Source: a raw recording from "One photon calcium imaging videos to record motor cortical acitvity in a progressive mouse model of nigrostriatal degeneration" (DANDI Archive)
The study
MitoPark mice gradually lose nigrostriatal dopamine neurons, a model of progressive parkinsonism. The authors imaged primary motor cortex (M1) in MitoPark and control mice repeatedly, at several ages, during a reach-to-grasp task.

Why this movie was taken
It is one recording of many in that series; nobody chose it for what it shows, so it may be uneventful. MitoPark mouse ncb2696, 20-week age point, freely moving; reach times are not given. Virally delivered GCaMP6f (CaMKII promoter) brightens as calcium rises when a neuron fires; the cells are listed as layer 5 corticospinal. A head-mounted one-photon microscope views M1 from the side through a prism lens. Left: fluorescence with out-of-focus glow, fixed contrast; any blood vessels look dark. Right, same field: local dF/F minus its 25 px blur, zeroed at each pixel's 25th percentile, black -0.3% to white +4.0%; active neurons flash as bright spots, but vessel edges can also show with motion or width changes. Field-wide changes are removed on the right. Recorded at 20 Hz, 7 raw frames averaged per frame (0.35 s), so fast events blur. Excerpt 0 to 59.45 s, 171 frames, from raw frames 11521-12717 of 24941. No motion or bleaching correction; scale not recorded; view may be rotated or mirrored.

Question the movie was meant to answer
What activity do M1 neurons show, where and when, in a MitoPark mouse at this age?

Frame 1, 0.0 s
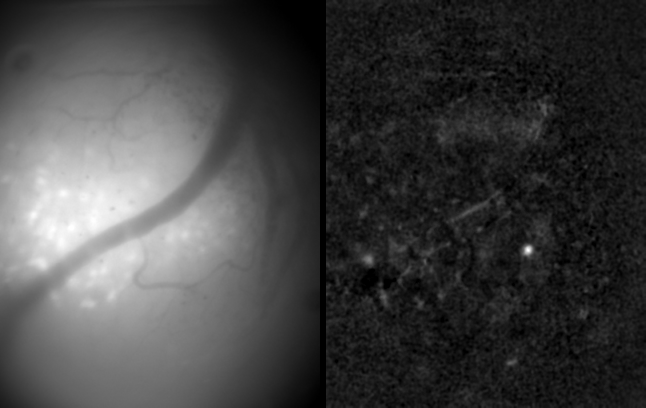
Layer 5 corticospinal neurons in M1 carry motor commands to the spinal cord, integrating thalamic, sensory and other cortical input. In MitoPark mice, losing nigrostriatal dopamine should alter basal ganglia output to motor thalamus, and so the drive these cells receive; the smaller direct dopamine supply to M1 may also change. When such a neuron fires, calcium enters through voltage-gated channels and GCaMP6f brightens, then fades over a few hundred milliseconds or more, so each flash probably reports a spike burst rather than a single spike. The recording asks which cells fire, how often, and whether together.

The labelled cells lie in a dense patch on one side of a large blood vessel and a sparser one on the other, with fine branches nearby. Much of their steady glow is baseline and out-of-focus indicator, so brightness there does not mean firing. Right now activity is sparse: one neuron in the sparser patch stands well above its own baseline, and a weaker spot, probably a second cell, lies beside the vessel in the denser patch. Most other labelled cells are near baseline. The streak and dark patches along the vessel more likely reflect slight tissue movement or a change in vessel width than firing. Without reach times, I cannot link this activity to behaviour.

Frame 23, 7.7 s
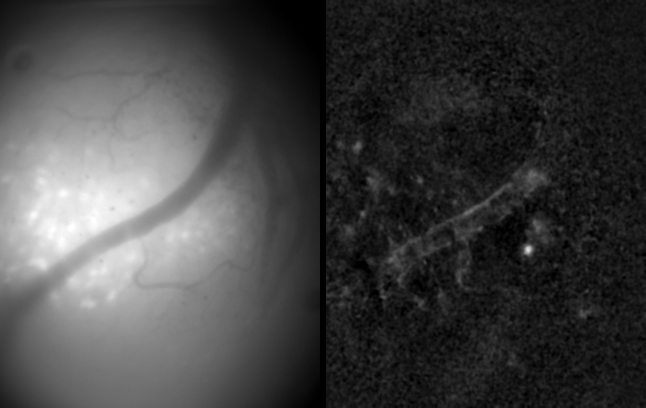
The neuron in the sparser patch keeps firing, while other cells join only briefly. Its calcium dips by 1.8 s, recovers by 3.1 s, falls again by 4.9 s, peaks around 6.3 s and is declining by 7.7 s. GCaMP6f would normally fade well within this time, so the cell is probably being re-driven by repeated bursts or uneven sustained firing. The diffuse glow beside it late in the interval may be an out-of-focus neighbour.

From about 2.4 s, a few cells in the small cluster across the vessel from the dense patch brighten together and peak near 3.1 s, with an isolated cell farther out peaking at 2.8 s; the cluster is near baseline by 5.2 s. That suggests a short shared input, though scattered light could exaggerate their synchrony. In the dense patch, weaker spots come and go, but one outer cell gives a clear single burst at 4.2 s and one at the patch's outer edge follows at 4.9 s.

The vessel's outline strengthens along both walls and a side branch, while its width is unchanged and its interior becomes slightly less dark. That fits slightly less absorbing blood better than a sideways movement, and is not neuronal firing.

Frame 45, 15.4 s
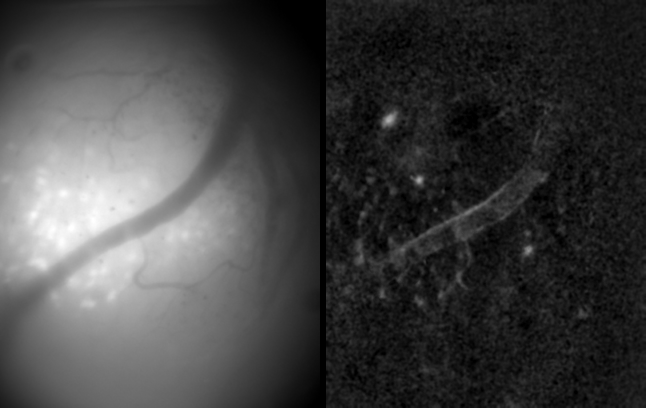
Activity passes from one layer 5 neuron to another rather than recruiting the population together. The persistent cell in the sparser patch fades by 9.1 s, is near baseline from 10.1 to 14.0 s, and is moderately active again at 15.4 s. It therefore fires in episodes with pauses, probably as its input fluctuates.

Meanwhile, a cell in the dense patch flares at 9.1 s and fades over the next 1 to 2 s. Beyond that patch near the fine branches, one cell fires at 10.1 s and its neighbour takes over from 10.8 s. This second cell peaks three times, near 11.2, 13.3 and 15.0 s, with dips between, so it is being re-driven by separate bursts. One cell of the small cluster across the vessel fires alone at 11.5 s, so its members are not locked together. A further dense-side cell flares at 13.6 s and is strongest at 14.7 s.

The broad, soft glows near 9.1 s are probably deeper cells or neuropil. The vessel outline now persists with a brighter interior as the vessel narrows by about 1%, which fits slightly less absorbing blood.

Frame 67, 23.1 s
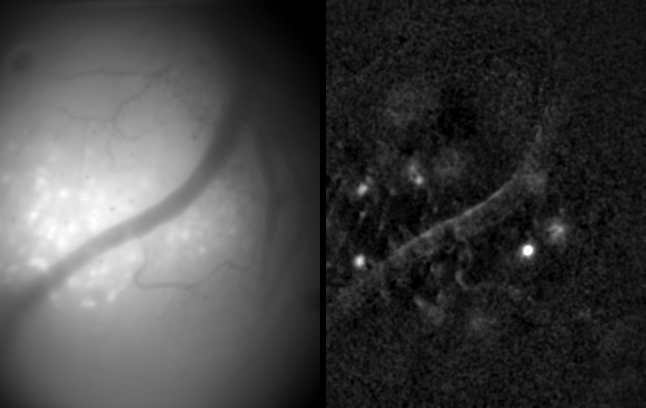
Layer 5 firing keeps moving between cells, then briefly overlaps in more of them. The cell near the fine branches is almost back to baseline by 16.8 s. At 17.8 s a different cell on that side flares beside a softer, probably deeper source, and both have dimmed by 19.2 s. Of two cells flanking the vessel's upper bend, one gives a single burst near 18.9 s, while the other fires weakly at 17.5 s and again more strongly at 19.6 s.

Two cells instead fire repeatedly. The persistent sparse-patch cell flickers, peaks at 20.3 s, dips at 21.3 s and is at its brightest of this interval at 23.1 s. A dense-patch cell beside the vessel peaks near 18.9 s, weakens by 20.6 s, then strengthens again. Such rebounds require new calcium entry, so fresh bursts.

At 23.1 s these two coincide with at least two other dense-side cells and a diffuse source beside the sparse-patch cell. Shared input, perhaps linked to movement, could explain this, but so could chance overlap. The vessel outline persists without a clear new trend.

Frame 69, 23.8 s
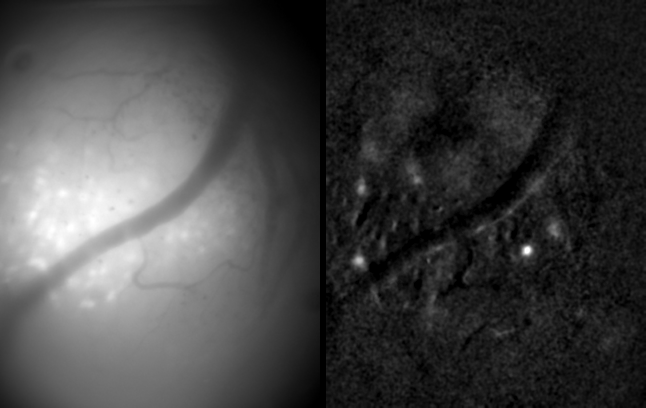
The labelled tissue shifts slightly between 23.4 and 23.8 s, as the burst of overlapping firing begins to fade. Cells on both sides of the large vessel move the same way by roughly 3% of the vessel's width, while the fine branches hardly move, so the tissue is displaced unevenly rather than as one rigid block. The large vessel now has one darkened wall and one brightened wall, and its side branch shows paired dark and light edges. Dilation alone should darken both walls, so displacement fits better. The mouse probably moved its head or body, shifting the brain under the lens, but no behaviour is available to confirm this.

The sparse-patch cell stays strongly active, so it is probably still being driven, and its diffuse neighbour dims. On the dense side, the cell beside the vessel remains elevated, while the two sources farther from the vessel weaken, consistent with calcium clearance after bursts, though the shift could also lower their signal. The new streaks among dense-patch cells are best read as displaced baseline glow, not recruitment. The overlap preceded the visible shift, which makes movement-related firing possible but unproven.

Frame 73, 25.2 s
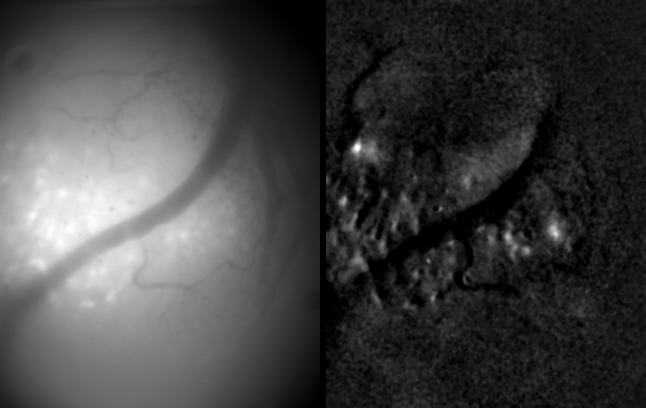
Layer 5 activity now becomes more widespread, and the large vessel dilates. As the sparse-patch cell's calcium falls steadily, its diffuse neighbour brightens from 24.8 s, and several cells between it and the vessel rise with it. Across the vessel, a cell at the edge of the dense patch flares beside a diffuse source, staying bright at 25.2 s, while a softer glow spreads along the vessel's bend. The dense-patch cell beside the vessel fades, so this is a new set of active cells rather than growth of the earlier overlap.

The tissue displacement eases at 24.5 s and returns by 25.2 s. By then the vessel is about 3% wider than at 23.1 s and its core about 2% darker, with the side branch dark as well. The surrounding tissue glow rose by 1 to 2% at 24.1 to 24.5 s but has already fallen back, so the vessel is losing light itself, as expected when it holds more blood. This lag fits neurovascular coupling: in awake mice, locomotion dilates cortical arteries, and blood volume trails pyramidal-cell calcium by roughly half a second [PMC7556878]. A pressure change during movement is also possible, and this vessel may not be an artery. Activity spreading just after the shift suggests shared movement-related drive or sensory feedback, but residual motion may exaggerate the small spots.

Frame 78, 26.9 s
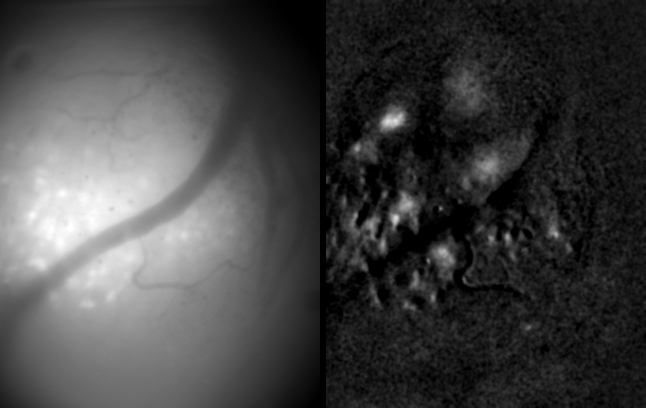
Layer 5 activity moves to a new set of sources on both sides of the vessel, as the earlier ones decline. The cell at the dense patch's edge and the active cells in the sparser patch fade over about 1.5 s, consistent with calcium clearance as their firing slows. From 26.2 s a source near the fine branches lights up and keeps brightening to 26.9 s, suggesting continued spiking. Another dense-patch source, nearer the vessel's middle, rises with it, and a compact cell next to it jumps at 26.9 s. A source across the vessel near the side branch is brightest at 26.6 to 26.9 s. Part of the glow along the vessel's bend sharpens into a local source, and a fainter, broader one appears beyond the fine branches.

Most are wider than the in-focus cells, so they are probably defocused neurons or local neuropil. Their near-shared onset suggests common input, perhaps movement-related. The tissue is still displaced as far as at 25.2 s, so the fixed streaks persist, but these growing, separate sources are hard to explain by motion alone. The vessel is still about 3% wider than before the shift, so the dilation has not eased, although its core is now slightly less dark.

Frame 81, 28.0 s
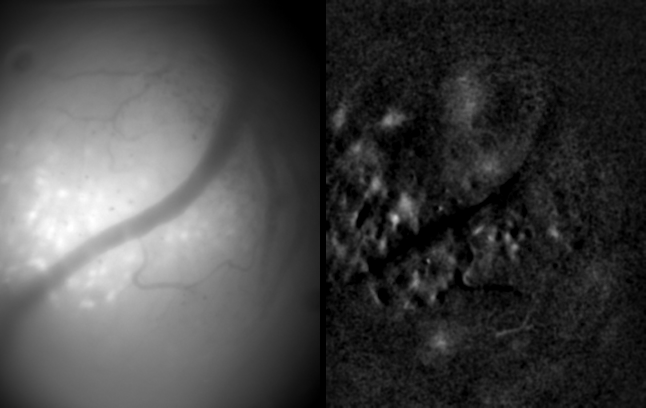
Most of the layer 5 sources recruited after the tissue shift are now winding down, each at its own pace. The source across the vessel near the side branch drops sharply by 27.3 s and is almost gone by 27.6 s. The one near the fine branches and the one at the vessel's bend fade more gradually, consistent with calcium clearance as firing slows, perhaps with a few late spikes. The dense-patch source nearer the vessel's middle stays active, with the small bright cell beside it peaking at 27.3 s. The broad glow beyond the fine branches also persists, probably from deeper cells or neuropil.

New activity is smaller: a soft source beyond the small cluster emerges at 27.6 s and strengthens by 28.0 s, when one or two dense-side sources also rise. A thin, branched line farther out could be a calcium-filled neurite, but a capillary shifting or changing its blood content is equally possible. The vessel stays dark because it is still 2 to 3% wider than before the shift and the tissue is still displaced; both are only starting to reverse.

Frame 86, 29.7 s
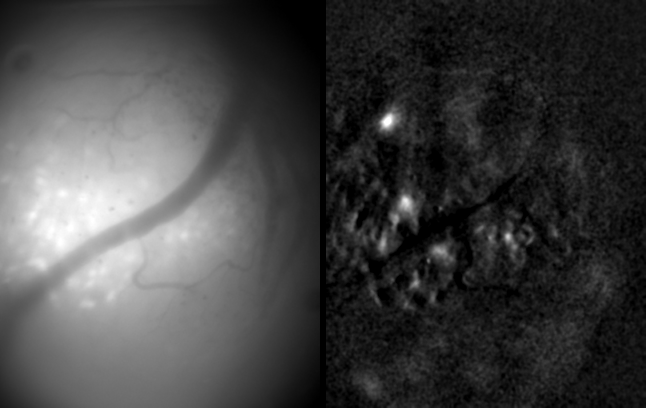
Layer 5 activity is now a relay of separate bursts rather than one shared rise. A cell in the small cluster across the vessel flares at 28.3 s and dims over the next second or so. The broader source near the side branch, almost silent since 27.6 s, brightens from 28.7 s, peaks at 29.0 s and then declines, so it has probably fired a second burst. A compact cell near the fine branches then rises sharply at 29.4 s and is still bright at 29.7 s. It stands out from a softer glow lingering there, which suggests renewed spiking in one in-focus neuron. In the sparser patch, a second neuron closer to the vessel begins to rise from 28.7 s, while the one that fired repeatedly before the shift is silent.

The dense-patch source nearer the vessel's middle is still strengthening at 29.7 s, but its small neighbouring cell fades by 29.0 s. The source at the vessel's bend peaks at 28.7 s and then fades with the broad glow beyond the fine branches, while the soft source beyond the small cluster dims too. Meanwhile, the vessel's dark outline narrows as the vessel slowly constricts toward its earlier width. The thin branched line vanished by 28.3 s, leaving its identity unresolved.

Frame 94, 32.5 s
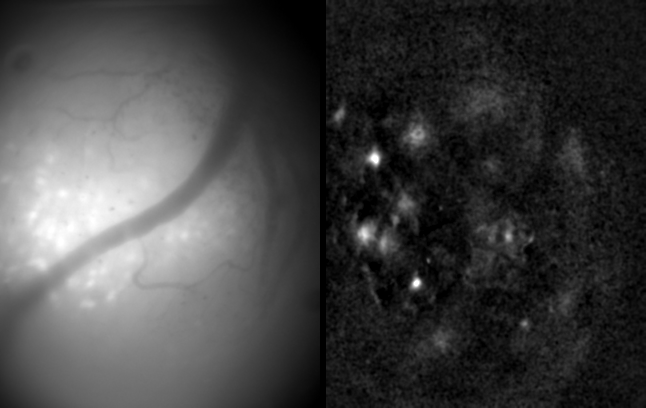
Layer 5 firing continues as a relay, with some cells giving single bursts and others being re-driven. The compact cell near the fine branches fades from 30.1 s and is almost gone by 32.2 s, a slow decline that may include a few late spikes. At 30.8 s the second sparse-patch neuron, the one closer to the vessel, and an isolated cell beyond the side branch peak together and then weaken. A soft, probably deeper source near the vessel's bend and a compact dense-side cell follow at 31.1 s. The sparse-patch neuron that fired persistently before the tissue shift stays silent. One cell in the small cluster across the vessel brightens by 30.8 s and remains strong to 32.5 s, probably through repeated bursts.

By 32.5 s the dense side takes over: a compact outer cell flares within about 0.3 s, and two neighbouring sources strengthen. A ring-shaped source near the fine branches brightens too; its dark centre could be a GCaMP-poor nucleus or a defocus effect.

The vessel's dark outline and many dense-patch streaks fade together, especially after 32.2 s, as the vessel continues to narrow slowly and the tissue drifts partway back.

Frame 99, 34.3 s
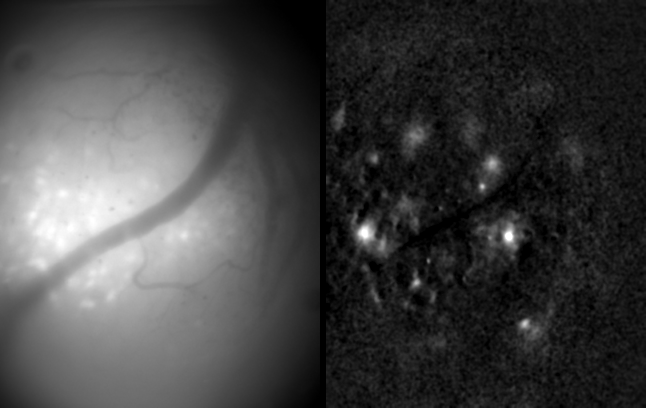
Layer 5 firing spreads to the vessel's bend and the sparse patch in staggered bursts, while the dense patch stays active. The compact outer dense-side cell stays bright to 32.9 s, then fades, and the small-cluster cell across the vessel follows from 33.6 s, consistent with calcium clearance as their firing slows. The sparse-patch neuron closer to the vessel rises from 32.9 s, is strong by 33.2 s and stays so to 34.3 s, so it is probably being re-driven. Another dense-side cell flares at 33.2 s and weakens by 33.6 s.

At the vessel's bend, a compact cell peaks near 33.9 s while its softer neighbour is still brightening at 34.3 s. Within the dense patch, a source some way from the vessel dips at 33.2 s, then rebounds by 33.9 s to become one of the brightest. The isolated cell beyond the side branch fires again at 34.3 s beside a diffuse source. These offset onsets suggest partly separate drives rather than one synchronous input.

The vessel's recovery at 32.5 s was incomplete: a dark line returns along the wall facing the fine branches as the vessel widens slightly again and the tissue shifts by a small amount.

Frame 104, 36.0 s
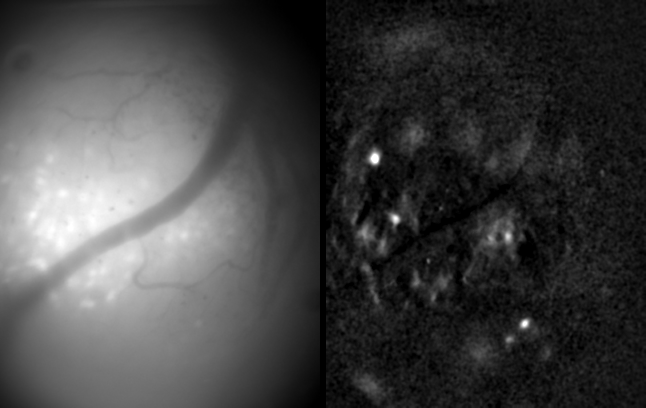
Layer 5 firing moves from the sparse patch and the vessel's bend to a few compact cells, mostly by separate bursts. The isolated cell beyond the side branch intensifies from 34.6 s, peaks near 35.0 to 35.3 s and then fades. A small neighbour emerges at 35.3 s, peaks at 35.7 s and dims. This short lag could reflect shared input reaching the two cells differently; a direct connection cannot be inferred.

On the dense side, the outer cell that fired at 32.5 s flares abruptly again at 35.0 s and stays bright to 36.0 s, too sustained for one brief burst, so its spiking probably continued. The deeper cell in that patch, last clearly active at 31.1 s, joins at 35.3 s and remains active. Both are therefore repeat participants rather than new recruits. The earlier sources at the vessel's bend, in the dense patch and in the sparse patch decline, consistent with calcium clearance.

The vessel's dark line almost vanishes at 35.3 s, then returns as broad glows appear far from the patches. This rapid reversal goes with tiny changes in vessel width and tissue position, perhaps alongside a diffuse neuropil rise.

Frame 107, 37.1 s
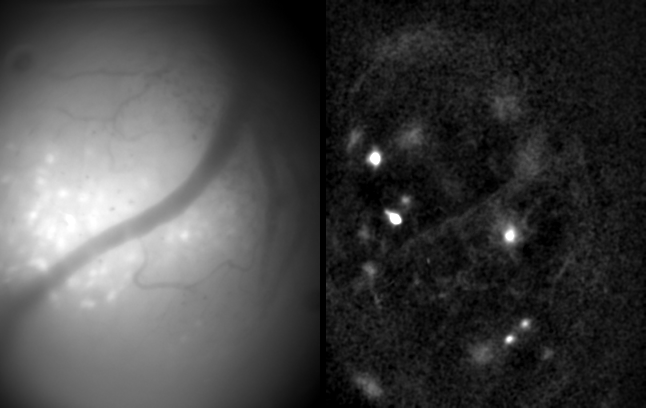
Layer 5 activity concentrates into a few strongly firing neurons on both sides of the vessel. The outer dense-side cell stays bright and strengthens again by 37.1 s. The deeper cell in that patch jumps at 36.4 s and holds, so both are probably still spiking. The deeper cell's tapered end, pointing away from the vessel, could be calcium in a proximal dendrite or an overlapping neighbour. The sparse-patch cell climbs steadily from 36.4 s within a soft halo of scattered light or active neuropil. Their staggered rises suggest overlapping but separate drives.

Beyond the side branch, the isolated cell dims as its small neighbour flares again by 37.1 s, so the pair's order of activity is not fixed. A weak cell also appears beside the deeper dense-side cell.

The vessel's dark line gives way to a faint bright one and most patch streaks fade, suggesting the tissue is returning toward its usual position or focus. The cells brighten meanwhile, which favours real firing over motion.

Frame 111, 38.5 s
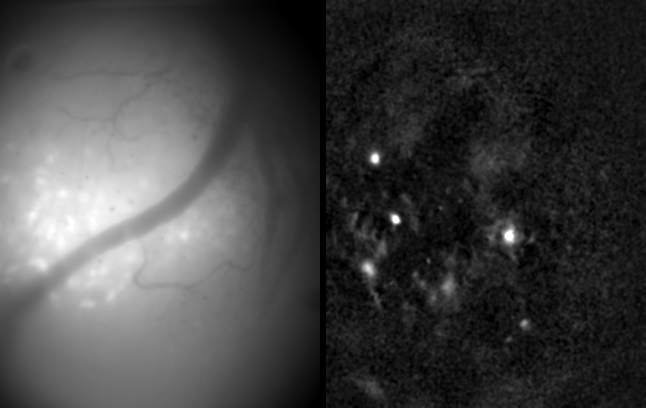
Layer 5 activity is narrowing to one sustained neuron, while new sources start beside the vessel. The sparse-patch neuron stays near its peak throughout, longer than one calcium transient should last, so it is probably still spiking. The outer and deeper dense-side cells decline over the 1.4 s, and the weak cell beside the deeper one is largely gone by 37.8 s. The pair beyond the side branch falls from 37.4 s at unequal rates, leaving one cell weakly active. Calcium clearance with differing amounts of late firing would explain these decays.

A dense-side source lying against the vessel wall, distinct from the dense-patch source that peaked near 34 s, rises from 38.1 s after a weaker burst at 36.8 s. A soft source across the vessel near the side branch emerges by 38.5 s, probably defocused cells or neuropil. A thin line running from the wall source across the vessel was visible before it brightened, so it may be a neurite or a fixed edge. Streaks return among the dense-patch cells, suggesting a renewed small shift that could enlarge these new signals.

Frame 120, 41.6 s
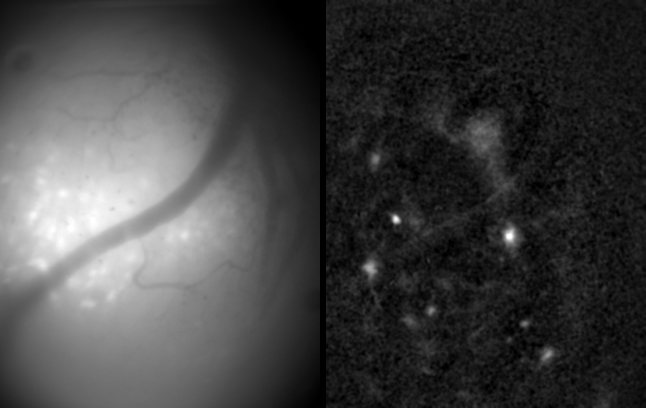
The sparse-patch neuron is still being driven after several seconds: its calcium dips by 39.9 s, rebounds by 40.6 s and remains high, so fresh spiking must be adding to the decaying signal. The deeper dense-side cell also persists, rebounding at 40.2 s after a dip, whereas the outer one fades slowly to about a fifth of its peak, as expected when firing becomes sparse.

Elsewhere activity keeps changing hands. The soft source near the side branch peaks around 39.5 to 39.9 s, then is lost by 41.3 s. The dense-side source against the vessel wall halves and then flares again at 41.3 s; its thin line does not follow these changes, which argues against a neurite sharing its calcium. By 41.6 s two cells beyond the small cluster and one beyond the isolated pair are active.

A broad glow between the fine branches and the vessel's bend grows from 40.6 s, probably from deeper cells or neuropil. The vessel alternates between dark and faintly bright, suggesting small reversible shifts, but the compact cells do not follow that pattern.

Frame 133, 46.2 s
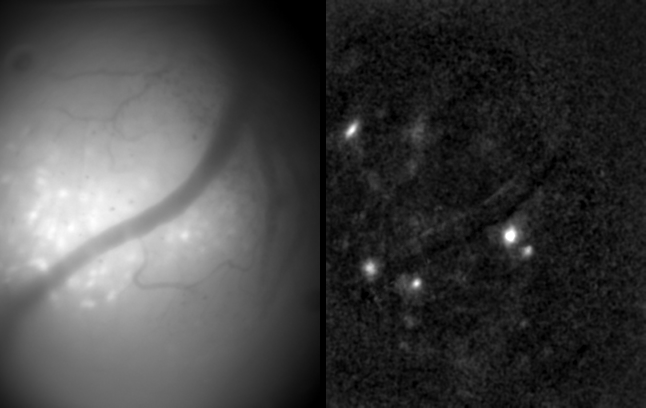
The sparse-patch neuron closer to the vessel remains the most persistent layer 5 source: its calcium dips at 42.3 to 42.7 s, recovers by 43.4 s and is strong at 46.2 s, so repeated bursts probably continue. The neighbour that joins it, faintly from about 45 s and clearly by 46.2 s, is the neuron that fired repeatedly before the tissue shift and has been almost silent since about 28 s. The two adjacent cells can therefore be active separately or together. A diffuse band beside the pair at 44.1 s fades over the next second or so; it could be defocused neurites, neuropil or several deeper cells.

At the outer edge of the dense side, an elongated cell peaks near 42.7 s, a neighbour takes over at 44.1 to 44.8 s, and a third, also elongated, flares by 46.2 s. These turns suggest partly separate drives. The deeper dense-side cell and the broad glow near the vessel's bend decay, while one small-cluster cell builds from 43.4 s to a peak at 45.8 s.

The dense-side source against the vessel wall is also brightest at 45.8 s; its thin line nearly disappears at 46.2 s, when the source is still active. Paired dark and light vessel edges at 46.2 s suggest renewed slight displacement, but the staggered cellular rises began earlier.

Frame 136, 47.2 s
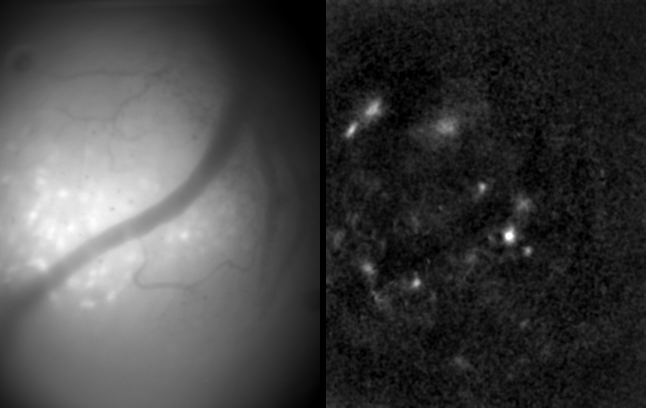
Layer 5 firing hands over from the established cells to a new set within about a second. The sparse-patch neuron and its neighbour peak together at 46.5 s; the neighbour then falls quickly while the main cell only eases, so the pair may share an input burst, with spiking probably lasting longer in the main cell. The small-cluster cell and the dense-patch source beside the vessel decline, consistent with calcium clearance. The thin line near that source returns as it dims, again fitting a displaced fixed edge.

By 46.9 s a compact cell on the dense side of the vessel's bend and a softer source across from it appear together, suggesting shared input or chance overlap. At the outer dense edge, the elongated cell fades as an adjacent, broader source rises, another handover there. A diffuse glow near the fine branches builds to 47.2 s, probably deeper cells or neuropil, while a faint source far beyond the small cluster comes and goes.

The paired vessel edges vanish by 46.5 s, before these new sources emerge, so that displacement is unlikely to explain them.

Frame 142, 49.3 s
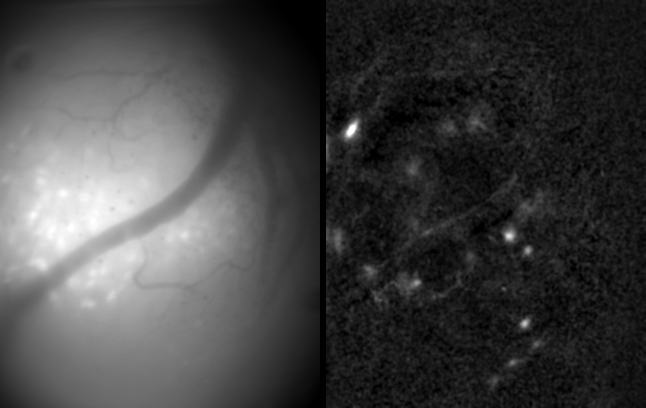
Layer 5 activity moves to a group far beyond the side branch as the persistent neuron eases. A source there appears at 47.6 s, peaks by about 48.3 s, then dims as the isolated cell nearby fires again and a row of spots lights up by 48.6 s, all weakening by 49.3 s. The aligned spots could be separate cells or a beaded dendrite; a lag of about 0.35 s is far too slow for back-propagation from the first source, so separate cells or later local input fit better.

The sparse-patch neuron has been declining gradually since its 46.5 s peak, to about half that level by 49.3 s, probably as its bursts become sparser. The soft signal beside it stretches into a curved band by 48.3 s, then fades, probably staggered defocused cells or neuropil, or perhaps a dendrite. The glow near the fine branches passes to an adjacent source before fading.

At the outer dense edge, both sources decay before the elongated cell flares sharply at 49.3 s. Bright vessel and side-branch lines then signal another small shift, which may exaggerate the sparse-patch neighbour's return, but the elongated cell's flare began at 49.0 s and is strong enough to favour renewed firing.

